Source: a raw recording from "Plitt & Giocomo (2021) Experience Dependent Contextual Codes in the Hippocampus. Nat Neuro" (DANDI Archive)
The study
Head-fixed mice run virtual linear tracks whose appearance is blended between two extremes (morph 0 and 1) during two-photon imaging of hippocampal CA1. It asks how prior experience shapes the way CA1 represents position and context.

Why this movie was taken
It is one of many sessions, an excerpt not chosen for its content. Awake male mouse R1 (CaMKII-cre) is in the rare morph group, trained largely on the extreme tracks. GCaMP6f in excitatory neurons of the pyramidal layer brightens as calcium rises. Left: fluorescence. Right: same field, rise above each pixel's clip median divided by local noise; bright spots are active cells, fine speckle is noise. Clip 0-44.95 s, 140 frames, about 0.32 s apart (5 raw frames averaged), 2x2 binned, rigidly aligned and smoothed over neighbouring frames, so fast events are blurred. No bleaching correction; scale not recorded; view may be rotated or mirrored. Laps: 53 (morph 0.75) to 1.2 s; 54 (0.75) 2.8-13.1 s; 55 (1) 14.8-27.9 s; 56 (0) 29.6-41.8 s; 57 (0) from 43.5 s. Rewards: 8.2, 23.8, 35.1 s. Licking: 7.1-10.5, 18.8-26.1, 33.6-37.8 s.

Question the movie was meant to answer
Which cells are active, and when, relative to track position, track version, running and reward?

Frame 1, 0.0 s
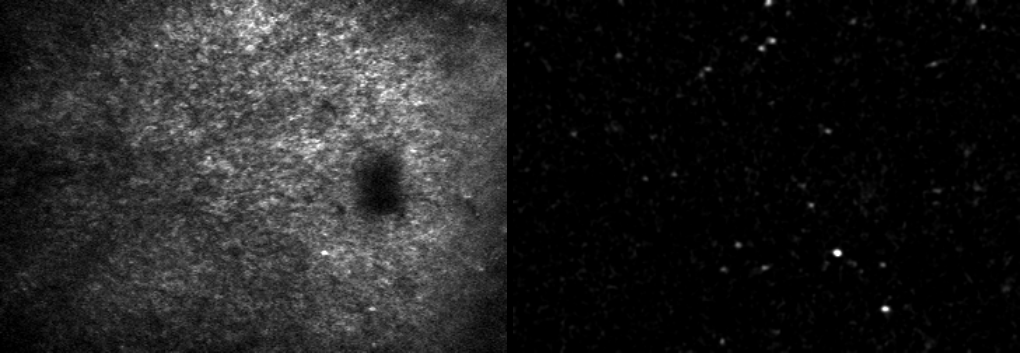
The CA1 pyramidal layer is a dense sheet of excitatory neurons, and here it is firing sparsely as the mouse finishes lap 53 (morph 0.75). Only two compact sources stand well above their own baselines, both on the same side of the dark oval gap, with a handful of weaker ones scattered elsewhere. The two strong ones also show in raw fluorescence, against a mottled background from many packed GCaMP6f-expressing cells and their neuropil. The gap holds little indicator and is probably a blood vessel or its shadow.

In CA1, a pyramidal cell typically integrates entorhinal and CA3 input and fires in a restricted part of an environment, its place field. Spikes open voltage-gated calcium channels; GCaMP6f binds the calcium and brightens, then fades over several hundred milliseconds, so the signal trails the firing. Different environments can recruit different cells, which is called remapping. The blended tracks test whether CA1 treats an intermediate as one of the familiar extremes or as something between, given this mouse's experience mostly of the extremes.

The active cells could be coding the end of the track, but one frame cannot separate position from track version, running or chance firing. Recurrence on later laps would be the test.

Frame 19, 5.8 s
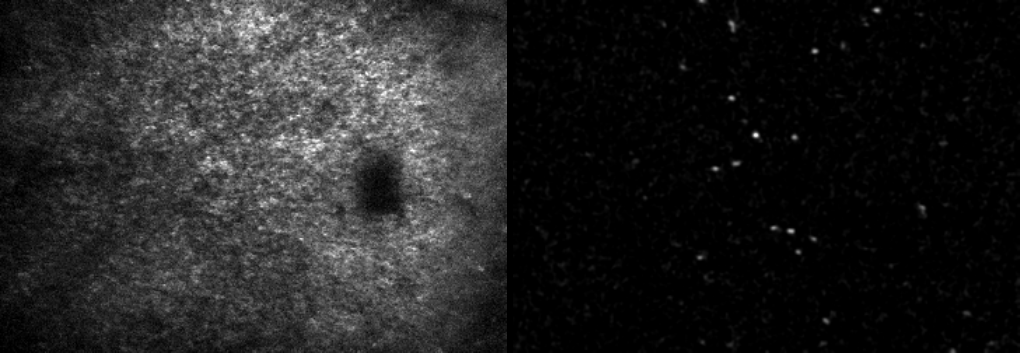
CA1 passes activity from one small set of cells to another as the mouse leaves lap 53 and enters lap 54 (same 0.75 morph). The two cells that led at the start fade to faint traces within about a second, which fits GCaMP6f clearing after brief firing. Other cells flash one after another in the gap between laps, each for about a second, while the mouse keeps running at over 70 cm/s.

At lap onset a cell across the field from the dark gap rises from weak at 2.9 s to the brightest source at 3.2-3.9 s, nearly doubling its raw fluorescence, and is quiet by 4.9 s. A second cell peaks beside its end, at 3.6 s. Both probably have fields near the track start, although running or the scene's appearance could also drive them.

The relay then broadens. Two far-side cells and others lead at about 4.2 s, near 100 cm, and a different, larger set peaks at 4.9-5.5 s, the busiest moment so far. By 5.8 s, near 220 cm, about ten modestly active cells remain, still before any licking or reward. Such turnover suits successive place fields, but one pass cannot establish them. Loose grouping may be chance, since CA1 place cells show no topography or local clustering in other work [PMC12933062].

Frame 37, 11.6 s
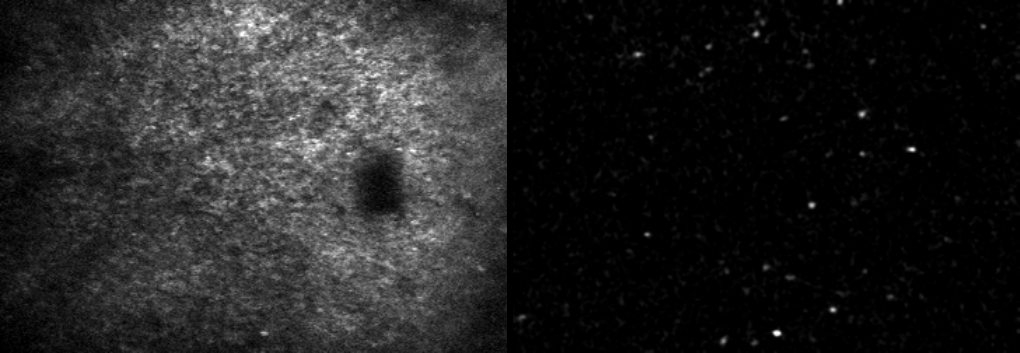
CA1 recruits its strongest cells so far around licking and reward, then turns them over and quiets while the mouse stands still. At 7.8 s, after licking starts but before the 8.2 s reward, several cells far from the dark gap fire strongly; two had begun by 6.8 s, before the first lick, so neither reward delivery nor licking can have started them. They may code this stretch of track (270-295 cm), slowing or anticipation. By 8.7 s most have faded, and a new set is active, including four cells clustered beyond the gap. Elsewhere, some CA1 cells keep firing fields tied to reward when it moves [PMC12229899], so either place or reward fits.

At 9.7-10.0 s the layer is nearly silent, with only faint remnants. The recorded position moves only from 294 to 297 cm between 8 and 10 s, so the lull fits immobility, although the strong 8.7 s set fired during the same stop, so stillness alone does not silence CA1. The tissue pattern is as stable here as at any time, which argues against tissue shift.

At 10.7 s, as licking ends and the mouse sets off again, one clustered cell brightens a second time beside a neighbour that was barely active before, so it probably fired another burst. By 11.6 s the pair is quiet and other cells lead, late in the lap.

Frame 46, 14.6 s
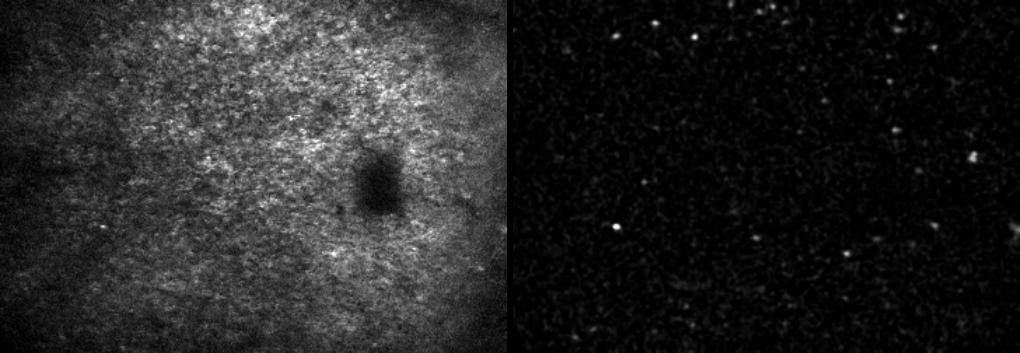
CA1 keeps handing activity between small sets of cells as lap 54 ends, then repeats the between-lap sequence it played after lap 53. At 12.3 s, two cells are strong. Both remain bright at 12.6 s, when another joins; by 12.9 s the newcomer leads while the first two have faded. With licking over and the mouse running fast, these suit late-track place fields. A further cell peaks about 0.2 s before the lap closes, as it did at the end of lap 53, so it probably codes the end of this track.

Lap 54 closes at 13.1 s, and the cells that then light in turn at 13.6, 13.9 and 14.2 s largely match those of the earlier gap: at least five recur at the same spots, in the same order and at nearly the same delays after the lap ends. The population pattern correlates about 0.7 between the two gaps, against less than 0.1 if cell identities are shuffled. This makes chance spontaneous firing an unlikely explanation. The last of them, far from the dark gap, still leads at 14.6 s, as it did at 2.6 s just before lap 54.

The lap 55 scene cannot be driving cells that fire before it begins. They may code elapsed time, distance run, or the transition itself; the two gaps last almost equally long, so these cannot be separated. Field-wide speckle rises at 14.6 s, so weak signals and the diffuse edge source need caution.

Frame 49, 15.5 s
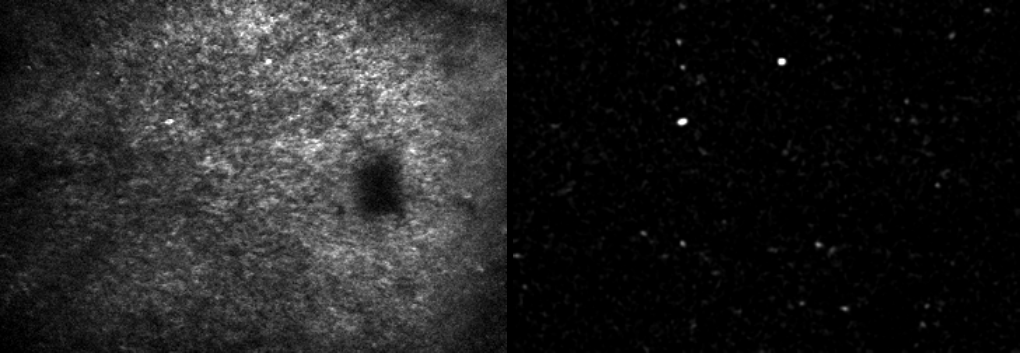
CA1 opens lap 55 (morph 1) with the same two cells that opened lap 54 (morph 0.75), recruited in the same order. The cell that led between laps is still bright at 14.9 s, faint by 15.2 s and lost in the background by 15.5 s. Another cell only flashes around 14.9 s. Meanwhile the first start-of-lap cell appears at 14.9 s and is strong at 15.2 and 15.5 s; the second emerges at 15.2 s and joins it. Both stand out in raw fluorescence, and their staggered, compact rises argue against a focal shift as the cause.

Each lies within a pixel of its lap 54 counterpart, at 3.2-3.9 s for the first and 3.6 s for the second, so these are almost certainly the same neurons. Both fire in roughly the first 65 cm of the track on both laps. That repeat supports place fields near the track start that tolerate the change from 0.75 to 1, though running onset at the lap's beginning or time since onset could produce the same timing, because the mouse runs the two starts at similar speed.

Sustained signal probably means a burst or continued firing, with slow GCaMP6f decay prolonging it.

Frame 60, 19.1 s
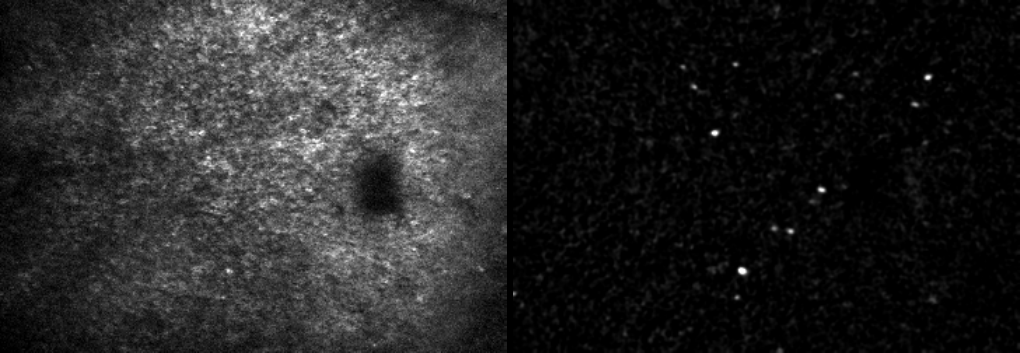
CA1 replaces its two early cells with a relay of others that closely repeats lap 54, although the track has changed from morph 0.75 to 1. Both early cells are quiet by 16.2 s, when a cell at the field's far side and one near the dark gap lead; by 16.8 s the first is gone, the second weak, and a new cell leads. A further cell emerges at 17.5 s, stays strong through 18.4 s and is dim by 19.1 s, probably because it fired longer.

These and several smaller sources are cells that lit in lap 54, mostly in the same order and within about 30 cm of the same track position: the far-side cells near 100-160 cm, the new leader at 160-180 cm. The 17.5 s cell had fired more weakly at 220-260 cm. A few differ, including one that fired near 90 cm in lap 54 and near 235 cm now. This is what stable place fields produce. Time since lap onset gives a similar order, since the mouse reaches 230 cm in 3.2 s on both laps.

Licking begins at 18.8 s. Two cells prominent at 19.1 s are already visible at 18.4 s, so licking did not start them. One also rose just before licking in lap 54, at about the same place, so approach or position fits better. Field-wide speckle also rises, perhaps from tissue movement, so weaker spots need caution.

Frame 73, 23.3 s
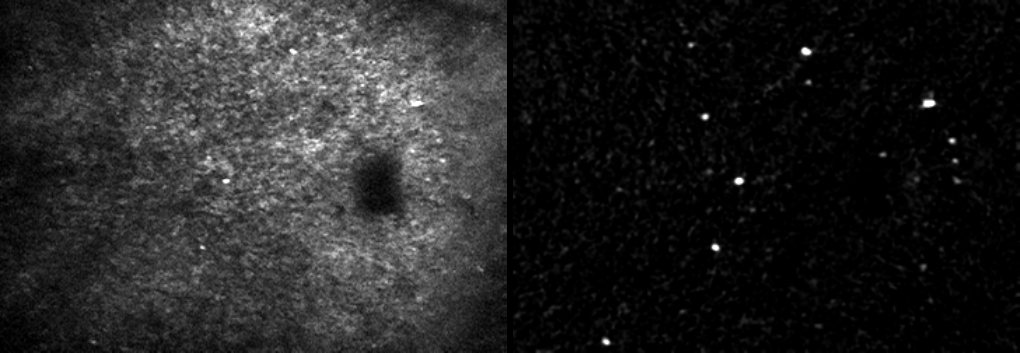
CA1 completes the sequence it shared with lap 54, then turns to a new, longer-lasting set before the reward. Two cells leading at 19.1 s are still bright at 19.7 s but gone by 20.4 s. Two more peak at about 20.0 s: the same neurons that peaked at 8.1 s in lap 54, just before that lap's reward. Both times the mouse is near 296 cm and about a second into licking, but here reward is still almost four seconds and 75 cm away. They therefore follow the place, slowing or licking, not reward delivery.

Beyond about 300 cm the match with lap 54 is lost. A cell near the gap leads at 21.3 s and fades by 22.0 s. One far from the gap is faint at 21.3 s and strong from 21.7 to 23.0 s; another goes from faint at 22.0 s to strong at 22.3 s and stays so. By 23.0-23.3 s another on the gap's side of the field joins them, bright in raw fluorescence too.

Reward comes at 23.8 s, so its delivery cannot explain these rises, and licking began over two seconds before them. The mouse creeps from 295 to 370 cm in four seconds, which would lengthen the signals as it passes slowly through place fields; anticipation of reward remains possible. None of lap 54's strong cells leads this later set.

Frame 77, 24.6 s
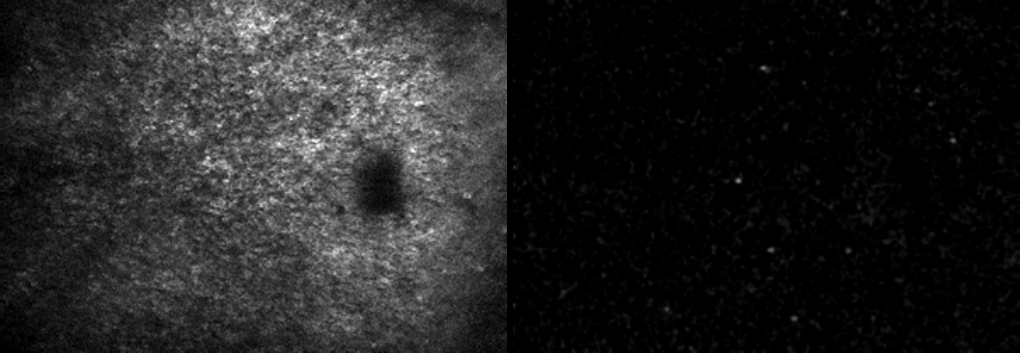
CA1 lets its pre-reward set fall silent around reward delivery at 23.8 s, without recruiting an equally strong replacement. The cells switch off in turn: one far from the gap is almost lost by 23.6 s, before reward, and most others dim by 23.9 s. The cell near the gap is faint by 24.3 s, while a more distant one stays bright in raw fluorescence until then and is only a trace by 24.6 s, the quietest moment so far. That last cell probably fired longest; the others' fading fits GCaMP6f clearing after firing stops.

Licking continues to 26.1 s, so licking alone does not sustain these cells. The mouse is not running out of their fields either: its recorded position stays at 370-371 cm from about the time of reward. It has probably stopped to drink. Place-cell firing often drops at rest, although some CA1 cells go on coding location during immobility [PMC13400744]. The staggered fading and steady tissue texture argue against a sudden focal shift.

Lap 54 also went quiet during a stop after reward, but only after new strong cells appeared within half a second. Here only weak ones do, and those lap 54 cells stay silent, so no reward-triggered response repeats.

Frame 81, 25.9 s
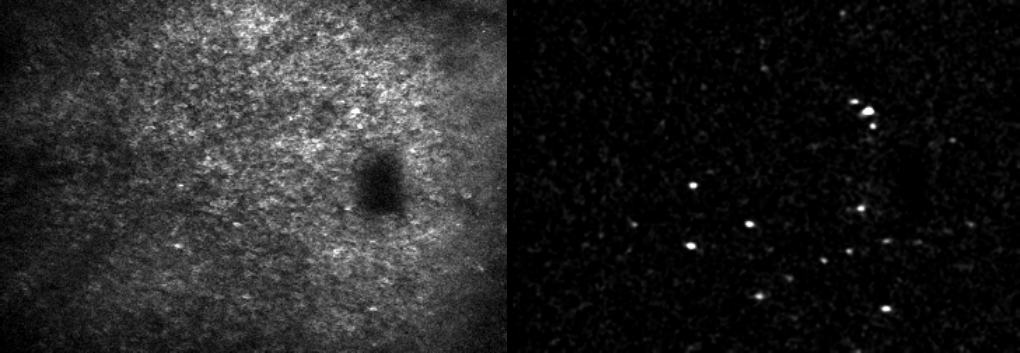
CA1 ends its post-reward lull by recruiting a new, larger set of cells, about two seconds after reward in lap 55 (morph 1), while the mouse has barely moved. One cell leads from 24.9 s and fades by 25.9 s. A second emerges at 25.2 s and stays strong, while a tight trio near the dark gap and two cells far from it become clear at 25.5 s and strengthen by 25.9 s. Several stand out in raw fluorescence, although a dark spot beside the gap fades as speckle rises, so a small focal shift may affect weaker signals.

The mouse is still licking and the recorded position is 373 cm at 26.0 s, against 371 cm at reward, so travel into later place fields cannot explain these rises. The cells may respond as drinking ends and the animal starts to move, or to reward with a delay. A ripple during rest could synchronise the later cells, but the spread of onsets argues against one ripple recruiting the whole set. Lap 54 also revived after a post-reward lull, but with different cells: its active pair lay beyond the gap and is not among these.

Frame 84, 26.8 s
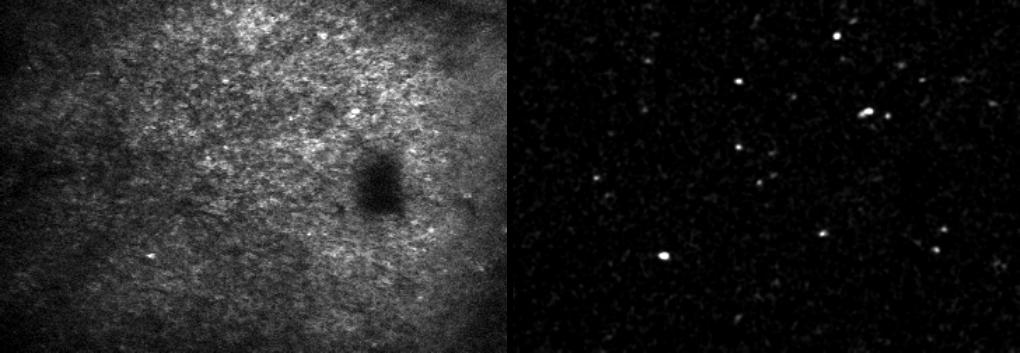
CA1 replaces most of its post-reward set within about a second as licking ends (26.1 s) and the mouse sets off from 373 cm, late in lap 55 (morph 1). The cells drop out in turn: one has dimmed by 26.2 s, while two far from the gap hold until then and are nearly lost by 26.5 s. Successors include a far-side cell and another beyond the trio, both rising from 26.5 to 26.8 s. The far-side newcomer overlaps in time with its fading neighbour, so this is a second cell, not displaced tissue.

The trio's brightest member outlasts the others. At 26.2 s its signal becomes elongated, because an adjacent cell joins it, and the pair weakens only by 26.8 s. Sustained firing or slow GCaMP6f decay could explain that persistence.

Staggered turnover fits the mouse running through late-track place fields, although the end of licking may contribute. The adjacent cell probably also fired at 11.3 s in lap 54, after that lap's reward. Otherwise the population does not resemble lap 54's at any matched delay after reward, in contrast to the close repeat before 300 cm. Reward came 73 cm later this time, so the reward may have reset what follows, but two laps cannot show that.

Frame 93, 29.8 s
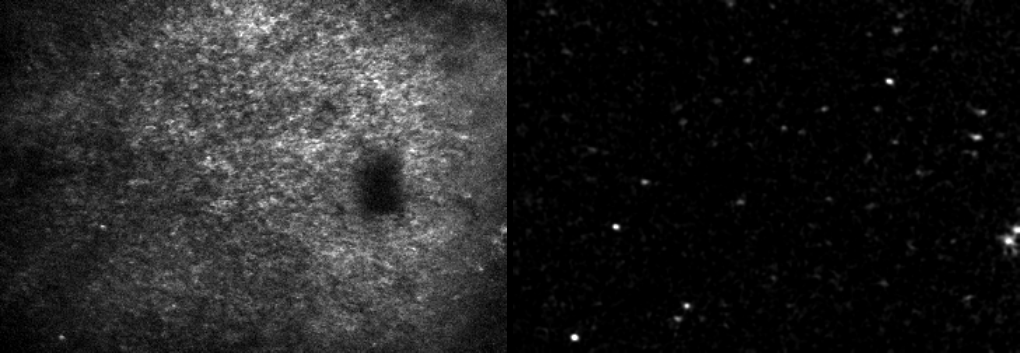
CA1 lets its late-track set fall away as lap 55 (morph 1) closes at 27.9 s, and again plays part of the between-lap sequence. The far-side cell stays strong to 27.2 s and is nearly gone by 27.8 s, as a neighbour brightens beside it. Many cells are active around 27.5-28.1 s, but another late one is lost by 28.5 s, when few are strong.

One cell beyond the gap then holds its signal from 28.5 to 29.1 s and is gone by 29.8 s; it was not prominent in earlier gaps. Others were. One that fired about half a second after laps 53 and 54 ended does so again at 28.1 s, and two compact cells that strengthen after 29.1 s had both fired late in the first gap, the far one again at 14.6 s, always about 1.5 s after the lap ended. They belong to the transition and are not evoked by the morph 0 scene, which starts only at 29.6 s. The population pattern matches the two earlier gaps at about 0.4-0.5, weaker than those match each other, so part of the sequence has been replaced.

Elapsed time, distance run or the coming lap could all drive such cells. A far-side cell and an irregular source at the field's edge also rise from 28.8-29.1 s; the edge source lit weakly at 14.2 s and may be adjacent cells or processes.

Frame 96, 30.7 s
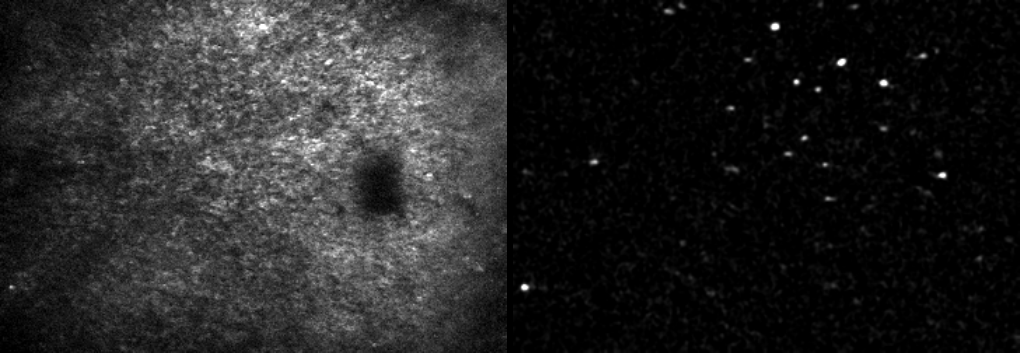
CA1 opens lap 56 (morph 0) with a largely different set of cells from the two laps before. The between-lap cells fade soon after lap onset, and the edge source dims more slowly and is nearly gone by 30.7 s. Several cells appear at 30.4 s, mostly in the half of the field containing the gap, and four are strong by 30.7 s, near 75-80 cm. One sits just beside a cell that led at 29.8 s; other sources hold position, so it is probably a neighbour.

Neither of the two cells that opened laps 54 and 55 fires in its early-track place; both remain at baseline. Two far-side cells that followed them do return, one weakly and one going from faint to strong, at similar positions. So part of the start-of-track population is kept while other members are exchanged. Lap 55 had 32 strong cells before 300 cm and shared 20 of them with lap 54, so ordinary lap-to-lap variation did not produce so complete a change between those laps. This fits partial remapping when the scene switches to the opposite extreme.

There is no licking and reward is over four seconds away. One morph 0 lap cannot separate context from other state changes, but the recurring far-side cells show that the imaged plane has not simply moved.

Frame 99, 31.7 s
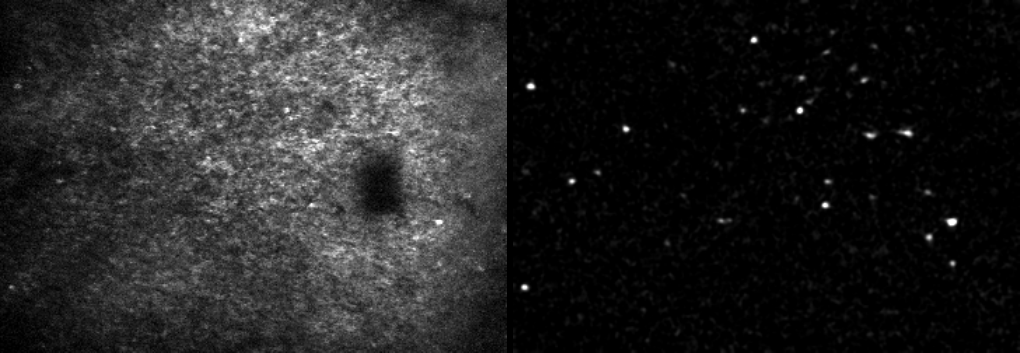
CA1 drops most of the start-of-lap set within about 0.7 s, then recruits another broad set about two seconds into lap 56 (morph 0). The four strong cells in the gap's half of the field are only slightly dimmer at 31.0 s and faint or lost by 31.4 s, while one further cell peaks briefly at 31.0 s. Two touching cells hand over: one fades as its neighbour brightens at 31.4 s. The far-side cell outlasts them all and is still visible in raw fluorescence at 31.7 s, probably because it kept firing.

Several new cells are faint at 31.4 s and strong by 31.7 s, near 115-140 cm, led by one beyond the gap. Here the divergence from laps 54 and 55 becomes nearly complete: apart from the far-side cell, the strong cells of those laps at this stretch stay at baseline, and the cells that fire were silent then. That is what remapping between track versions would produce.

The new cells' near-simultaneous rise could mean overlapping place fields or a brief population burst; the temporal smoothing cannot separate these. Licking and reward have not started, so neither explains it. The far-side cell's fixed position argues against tissue shift, although two elongated sources may be processes or motion.

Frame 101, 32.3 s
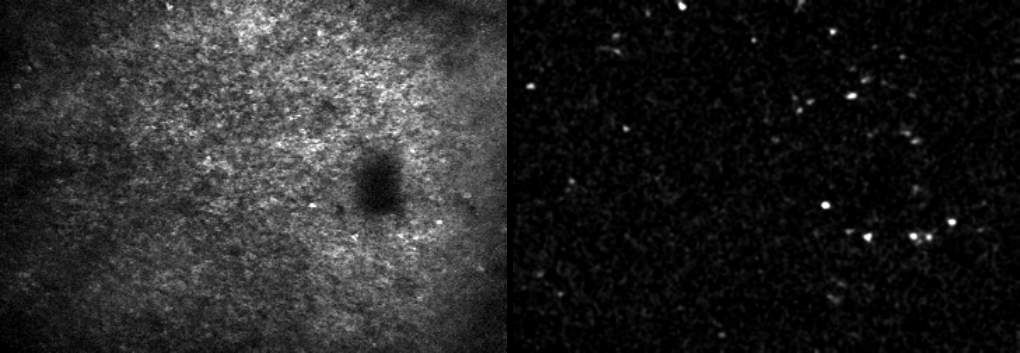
CA1 thins out its broad set over about 0.6 s and hands activity to new cells, mainly beside and beyond the dark gap, 2.7 s into lap 56 (morph 0). One far-side cell is nearly gone by 32.0 s, and several scattered cells hold until then but are faint by 32.3 s. The cell beside the gap instead strengthens and remains bright, while the leader beyond the gap fades only slightly. This unequal persistence weakens the idea of one brief population burst and better fits overlapping place fields, though GCaMP6f decay also varies with how strongly each cell fired.

Two cells beyond the gap go from faint at 32.0 s to strong at 32.3 s. One sits beside a cell that peaks at 32.0 s and then dims; both are visible together while others hold position, so these are neighbouring cells rather than displaced tissue. Another recruit strengthens on the opposite side of the gap. Licking is still over a second away, so neither it nor reward delivery drives this turnover.

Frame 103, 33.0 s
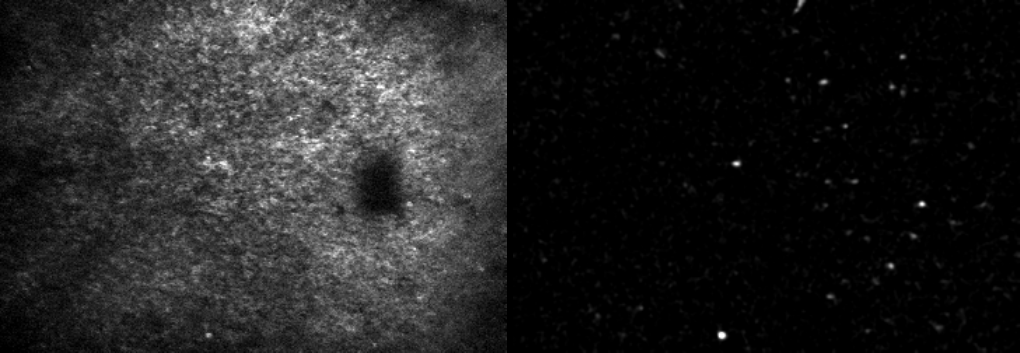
CA1 clears most of the cells around the dark gap and shrinks to a few active cells, 3.4 s into lap 56 (morph 0). They drop out in turn: the leader beyond the gap is faint by 32.7 s, and one of its two newly recruited neighbours is already lost. The other neighbour and a cell on the opposite side of the gap stay strong until then, and the cell beside the gap dims gradually; by 33.0 s all are faint or gone.

Successors start before this clearing ends. A cell far from the gap goes from a trace at 32.3 s to strong at 32.7 and 33.0 s, also in raw fluorescence, while one near the gap appears at 32.7 s and another far from it is clear only at 33.0 s. Staggered exchange again fits successive place fields, with licking still 0.6 s away. A thin source at the field's edge also brightens and persists, probably a dendrite crossing the imaging plane, since compact cells hold position.

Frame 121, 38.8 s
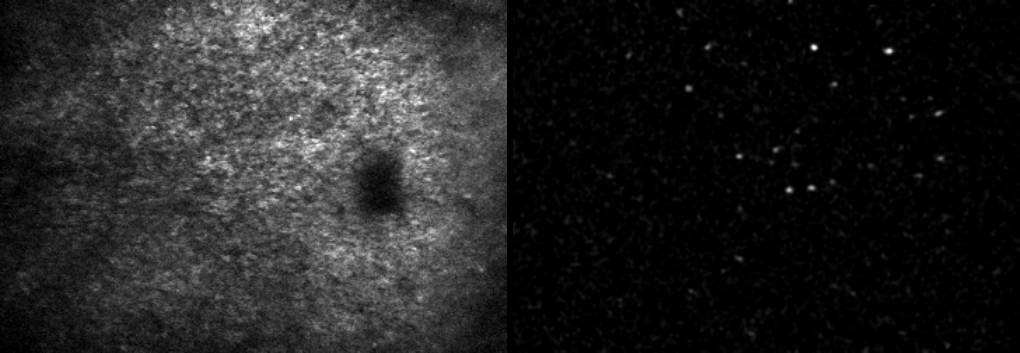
CA1 keeps exchanging small sets of cells through licking and reward, then falls into a post-reward lull and recovers. The far cell leading at 33.0 s is lost by 34.0 s, just after licking starts. By 34.9 s another largely new set is strong, again before reward (35.1 s, 280 cm). The cells that fired on approach to about 296 cm in laps 54 and 55, near the start of licking, stay at baseline, so licking or slowing alone does not drive them; they also need the right track version or position.

At 35.9 s two cells without a clear earlier signal are bright. They begin at about 35.2 s and may respond to reward or simply fire at this stop. A third is already a trace at 34.9 s, so reward did not start its response. One newcomer is gone by 36.9 s; the other and the third dim, then brighten again by 37.5 s, probably from renewed firing. None was strong after the earlier rewards.

Activity is lowest at about 36.5 s, although licking continues. One cell near the gap then strengthens to 37.5 s; by 38.8 s it is gone and others lead. A lull follows reward in morphs 0.75, 1 and 0, each time with the mouse almost at a standstill: here it is at 281 cm at 36.0 s and only 300 cm at 38.0 s. A pause to drink followed by renewed movement fits all three.

